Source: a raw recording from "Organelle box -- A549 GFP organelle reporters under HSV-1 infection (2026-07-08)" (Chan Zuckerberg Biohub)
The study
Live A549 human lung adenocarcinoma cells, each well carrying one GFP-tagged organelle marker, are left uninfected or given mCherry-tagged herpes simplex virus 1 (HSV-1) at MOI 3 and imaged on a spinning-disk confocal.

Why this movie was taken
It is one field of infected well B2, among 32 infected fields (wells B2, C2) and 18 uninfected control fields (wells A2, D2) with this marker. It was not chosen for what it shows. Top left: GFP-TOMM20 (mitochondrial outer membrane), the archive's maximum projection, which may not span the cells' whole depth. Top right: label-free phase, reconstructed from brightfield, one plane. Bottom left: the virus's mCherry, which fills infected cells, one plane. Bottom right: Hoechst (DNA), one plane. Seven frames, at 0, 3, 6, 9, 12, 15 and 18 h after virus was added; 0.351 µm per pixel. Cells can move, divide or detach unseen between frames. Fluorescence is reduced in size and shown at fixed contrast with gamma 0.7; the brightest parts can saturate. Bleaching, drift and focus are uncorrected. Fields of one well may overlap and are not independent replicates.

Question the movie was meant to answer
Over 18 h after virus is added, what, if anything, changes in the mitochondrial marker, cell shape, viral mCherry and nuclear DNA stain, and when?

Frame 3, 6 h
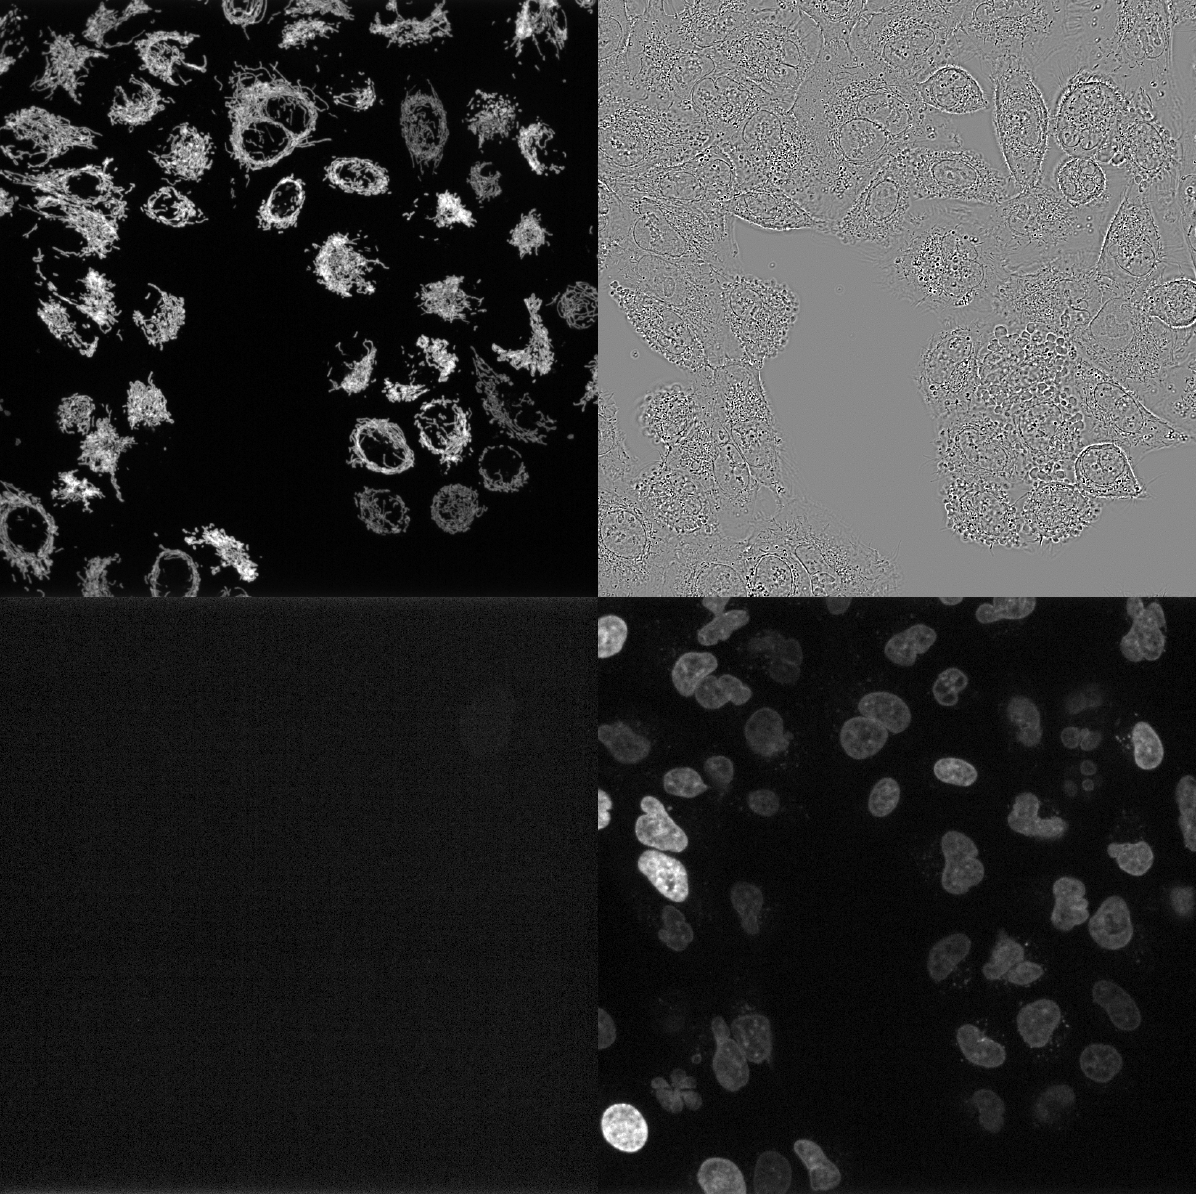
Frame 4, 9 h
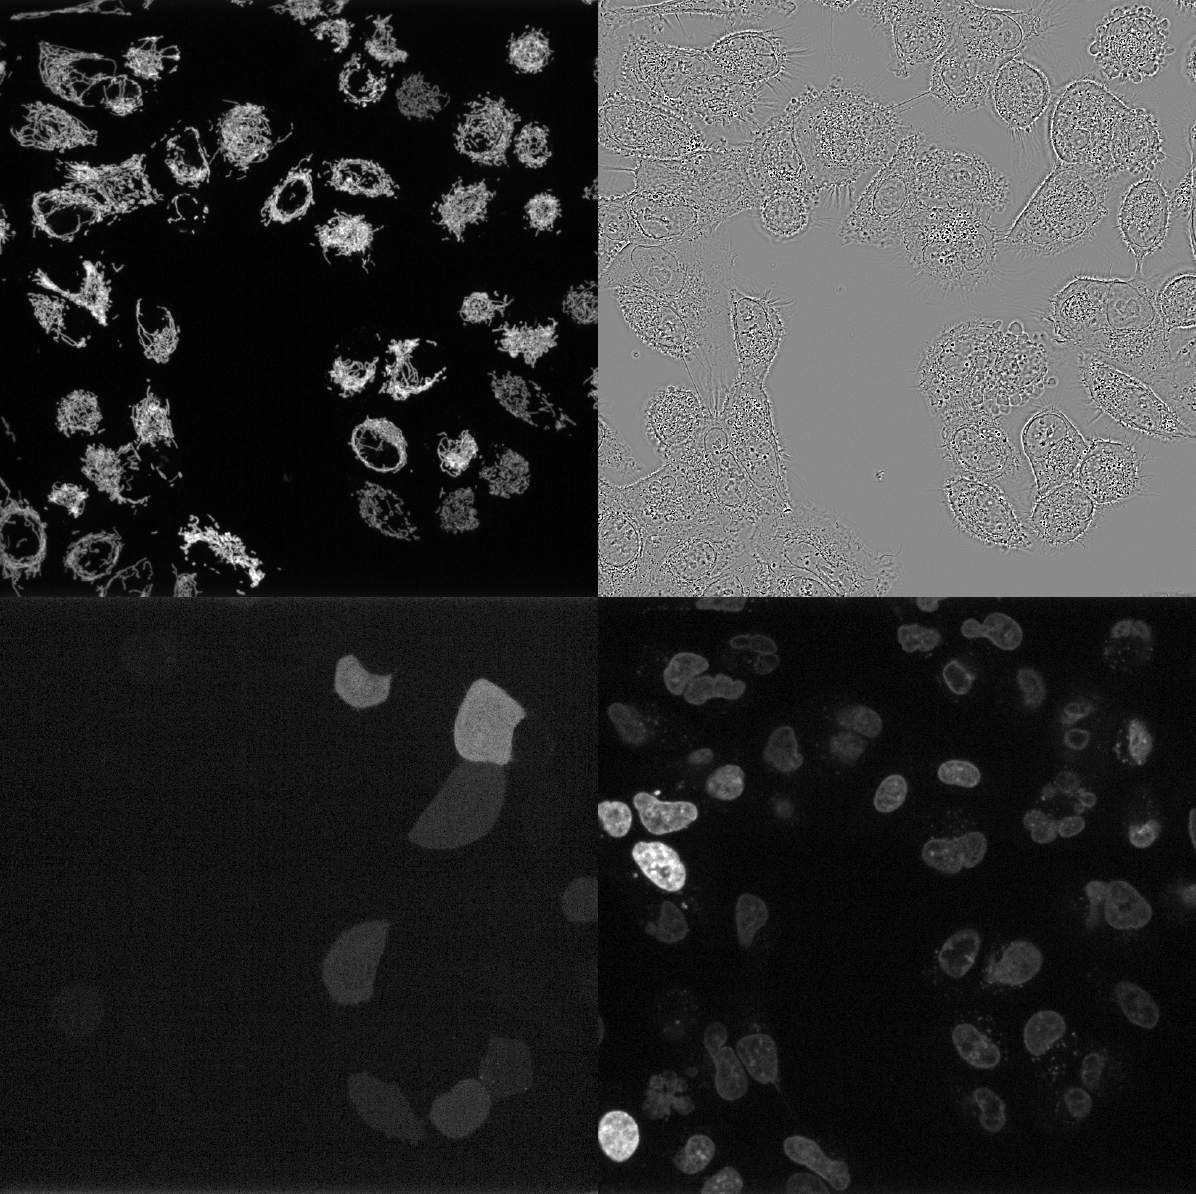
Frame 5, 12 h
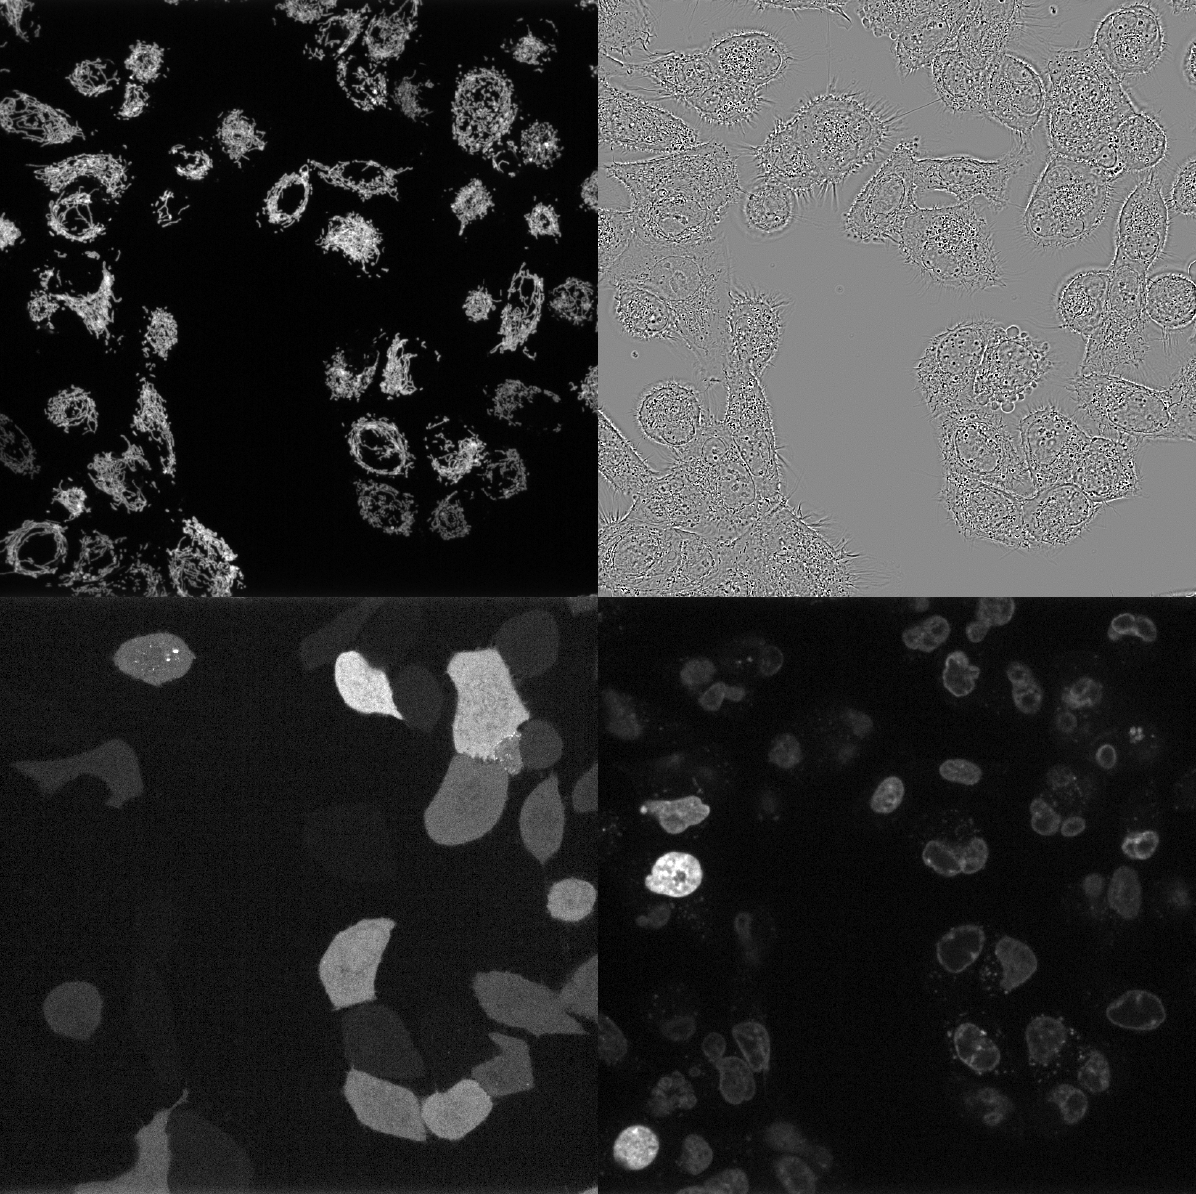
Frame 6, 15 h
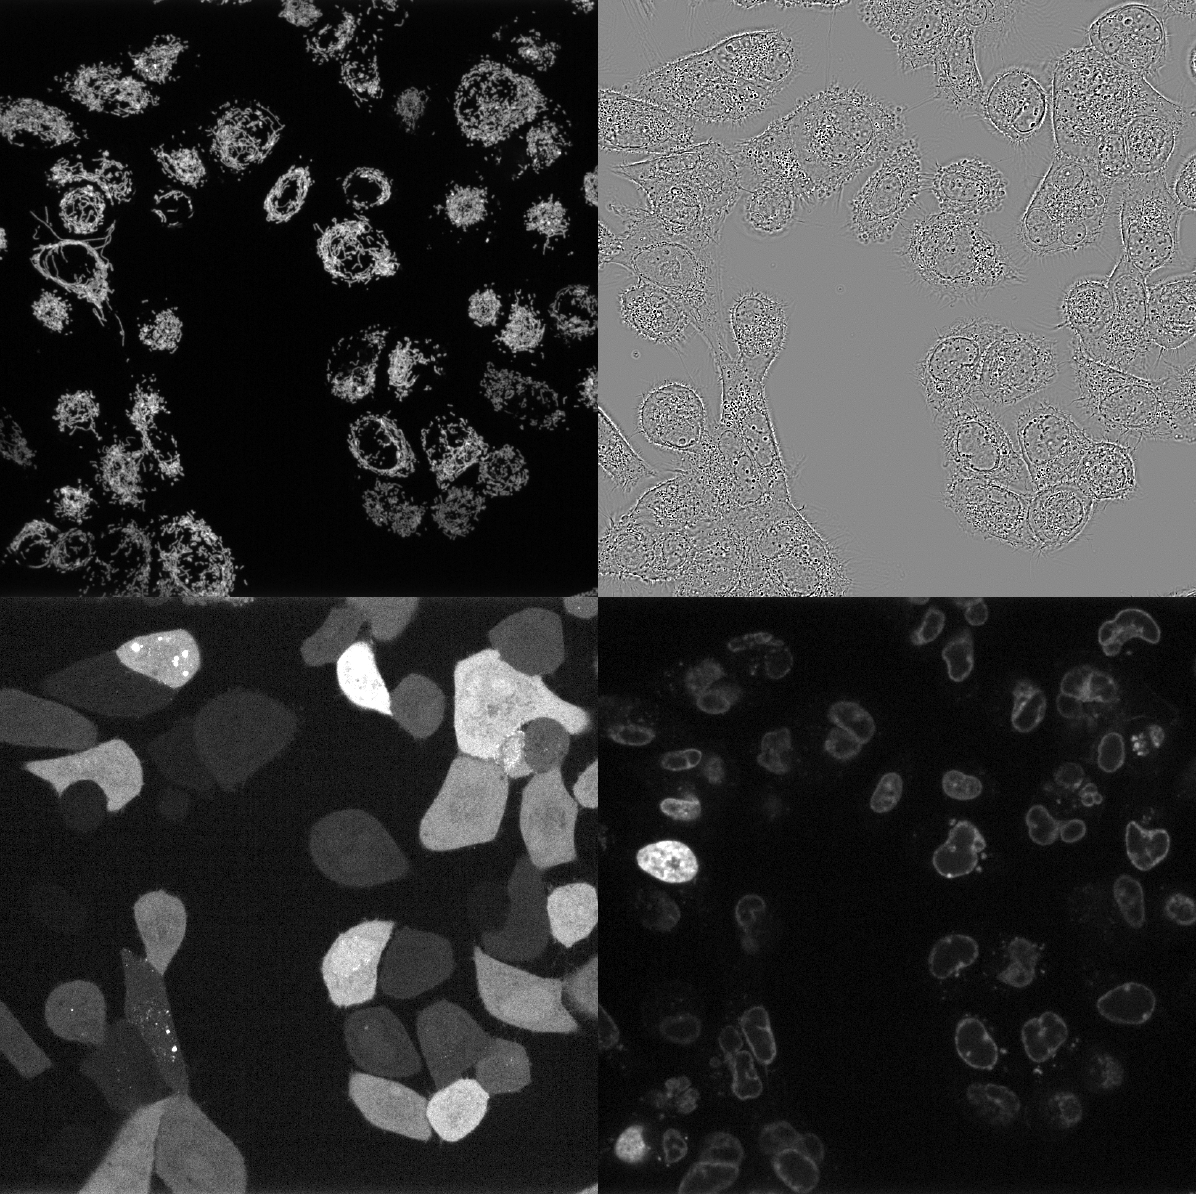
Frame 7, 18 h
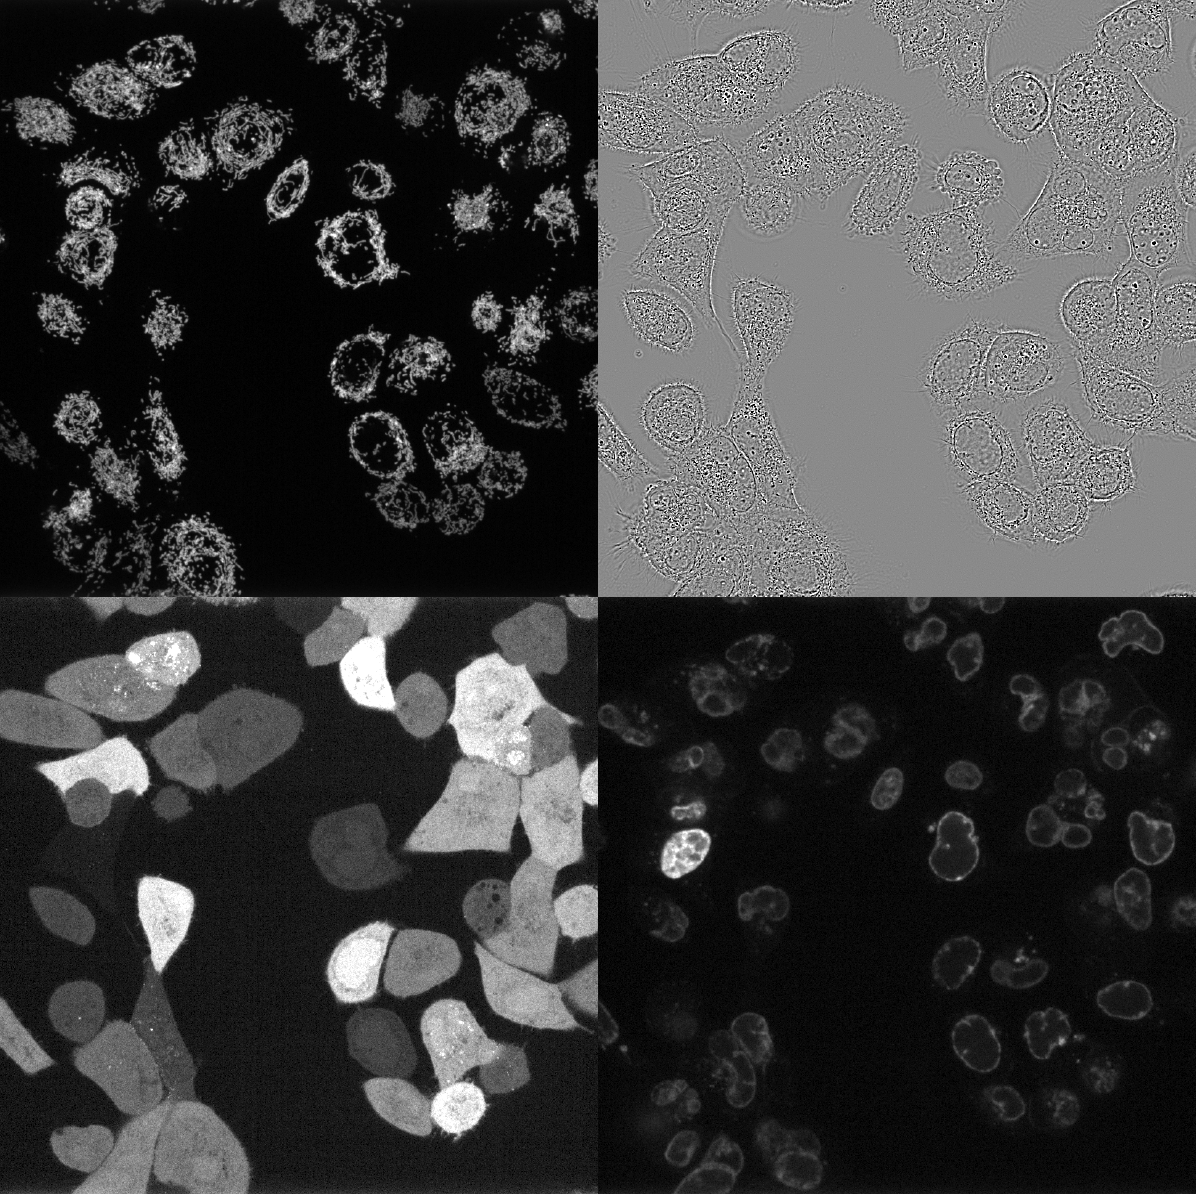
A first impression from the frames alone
Advanced nuclear remodelling in cells that make little viral mCherry. Seen: the cell beside the open area has a hollowing nucleus when its mCherry is barely detectable at 12 h. It stays dim at 15 and 18 h, while two fairly dim cells reach nuclear sections of about 300 and 370 µm² with smooth Hoechst rims (measured in the notes). Much brighter neighbours do not have proportionally larger nuclei. Established: growing HSV-1 replication compartments push host chromatin to the rim. Inference: genome replication and reporter output may be uncoupled, for example by strong replication with weak reporter expression, stalled late expression, or a reporter that lags. Polyploid or flatter nuclei, and single-plane sampling, are alternatives.

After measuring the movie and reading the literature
Two dim infected cells with fully hollowed nuclei
In one field of herpes-infected lung cells, two cells hollowed out and enlarged their nuclei as far as a bright neighbour while making several-fold less of the virus's red marker, but such cells were rare and, overall, brighter cells were more often hollowed.

What cannot be tested comes first. These movies contain no viral DNA stain, late protein or nuclear volume, so whether genome replication and reporter output are uncoupled is untested here. Population tests that could be run mostly go against general uncoupling.

The observation itself holds. Growing HSV-1 replication compartments push host DNA to the nuclear edge (established; PMC6832731). At 18 h, 2 of 12 dim in-focus nuclei in four infected fields were strongly rimmed, both in this movie; 6 of 26 bright ones were. Cell A, beside the open area, was just above background at 12 h (10.8), when a lobe already looked hollow by eye; it ended at mCherry 110, rim 3.90, 392 µm². Cell B ended at 123, 3.58 and 303 µm². Bright neighbour N ended at 907 or more, 3.72 and 258 µm². From 9 h, 0 of 178 sharp uninfected nuclei exceeded 1.6. Absolute area is weak evidence: A started at the 93rd percentile and uninfected nuclei reach such sizes. Growth was 1.56, 1.44 and 1.19-fold.

Since first detection, B and N hollowed in step while B made 3.5 and 5.7 times less mCherry. That is one pair. Across cells the link is loose but positive: rims rise from 4% to 78% between the dimmest and brightest classes, and aligned to detection rim and mCherry still correlate (0.45, n 28, at +3 h). I had thought rims complete near detection and then saturate. Only 5 of 28 nuclei were rimmed at detection, and rims kept rising in 8 of 13 later links, so that is not a general explanation. A stalled reporter specific to dim cells is not favoured, since bright rimmed cells also slow.

The persistent state did not repeat at 18 h in three other infected fields (0 of 7 dim nuclei). Two 15 h examples exist, one of which brightened.

Could processing produce it? mCherry and Hoechst are single planes, not projections; the GFP projection is not used. A single plane cannot readily create A's and B's closed rims, but it can hide rims in others: one nucleus lost its rim when the plane changed. Correlations depend on a focus filter and vanish without it. Three-hour sampling limits timing.

The simplest reading is ordinary variation. The nearest paper opened, PMC5161387, shows HSV-1 mCherry tracks the number of founding genomes; PMC12153267 shows adjacent late-reporter classes with similar genome copies. What remains new is a live pairing of rim and reporter in two cells. The record has no paper.

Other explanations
1. True uncoupling: full genome amplification with weak or stalled reporter/late expression (about 10%). For: A and B rise only about 1.2x from 15 to 18 h. Against: bright rimmed cells slow too (N 1.3x, a minimum because of saturation; links with rim above 2 and little saturation 1.12-1.83x); aligned correlations are positive; of tracked, in-focus cells still below 130 at +3 h or later, B is the only one with rim above 2 (A is missing because its track broke).
2. Dilution in a larger or thicker cell (about 8% as main cause). A's cell area is 724 µm² v 416 for N, but B's is 459; area x mean is still 5.6x (A) and 6.4x (B) lower than N. Volume unmeasured.
3. Large or polyploid starting nucleus: explains part of A's absolute area (93rd percentile at 0 h), not the rim or growth.
4. Focal plane: cannot readily create the sharp closed rims of A and B, but hides rims elsewhere. One C_2_5 nucleus rimmed at 15 h showed none at 18 h, so counts of unrimmed bright nuclei and the non-repeat at 18 h may be biased.
5. Reporter lag: fits A at 12 h and the C_2_5 cell; does not by itself fit A and B at 110-123 at 18 h.
6. Gamma, saturation, bleaching: values linearised; A and B unsaturated, saturated bright cells make the contrast a minimum; bleaching not corrected.

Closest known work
Nearest: PMC5161387 (opened): mCherry from HSV-1 (CMV promoter) varies between cells, keeps its relative level in an 18 h recording, and correlates with the number of incoming genomes that replicate. Explains dim but replicating cells; no nuclear rim analysis in the passages read.
PMC12153267 (opened): cells sorted by late-protein reporter; genome copies rise 57.8-fold f1 to f3 and 5.2-fold f3 to f6, no significant difference f3 v f4; f3 cells hold mostly nuclear B capsids. Closest on viral DNA at modest reporter; bulk sorted HeLa cells, no Hoechst rim.
PMC6832731 (opened): chromatin marginalisation and nuclear volume 690 to about 1000 µm³ at 12-16 h (Vero). Same nuclear change; no per-cell reporter comparison in passages read.
PMC6570482 (opened): about 100-fold ICP4 range; ICP4 rises with stage.
PMC5676043 (opened), PMC10901367 (opened): time-lapse expression variability and early/late reporter timing; no rim analysis in passages read.
Seen in searches, not opened: PMC5671993, PMC5378911, PMC5473834, PMC13757682.
Left as new: only the per-cell live pairing of Hoechst rim with reporter level, in two cells.

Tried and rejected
Early-saturation model: tested after first draft and largely not supported (5 of 28 rimmed at detection; rim still rose in 8 of 13 links).
Reporter stops once the nucleus is rimmed: no relation (rho -0.07, p 0.73, n 24).
Loose focus threshold (0.25) replaced by 0.45. The conclusion depends on it: without a filter, rim v mCherry is flat (rho 0.02 and 0.09 at 15 and 18 h), which I attribute to blur and merged masks but did not prove.
Per-movie correlations: all eight non-significant, two negative in C_2_5 and one in B_2_0 (n 6-17).
One low-mCherry rimmed call in C_2_5 (mCherry 1, 106 µm²) discarded by eye. An early B_2_0 call at 9 h (mCherry 3, rim 1.7, 142 µm²) was not inspected. Tracks are nearest-neighbour and not checked by eye except A, B, N.

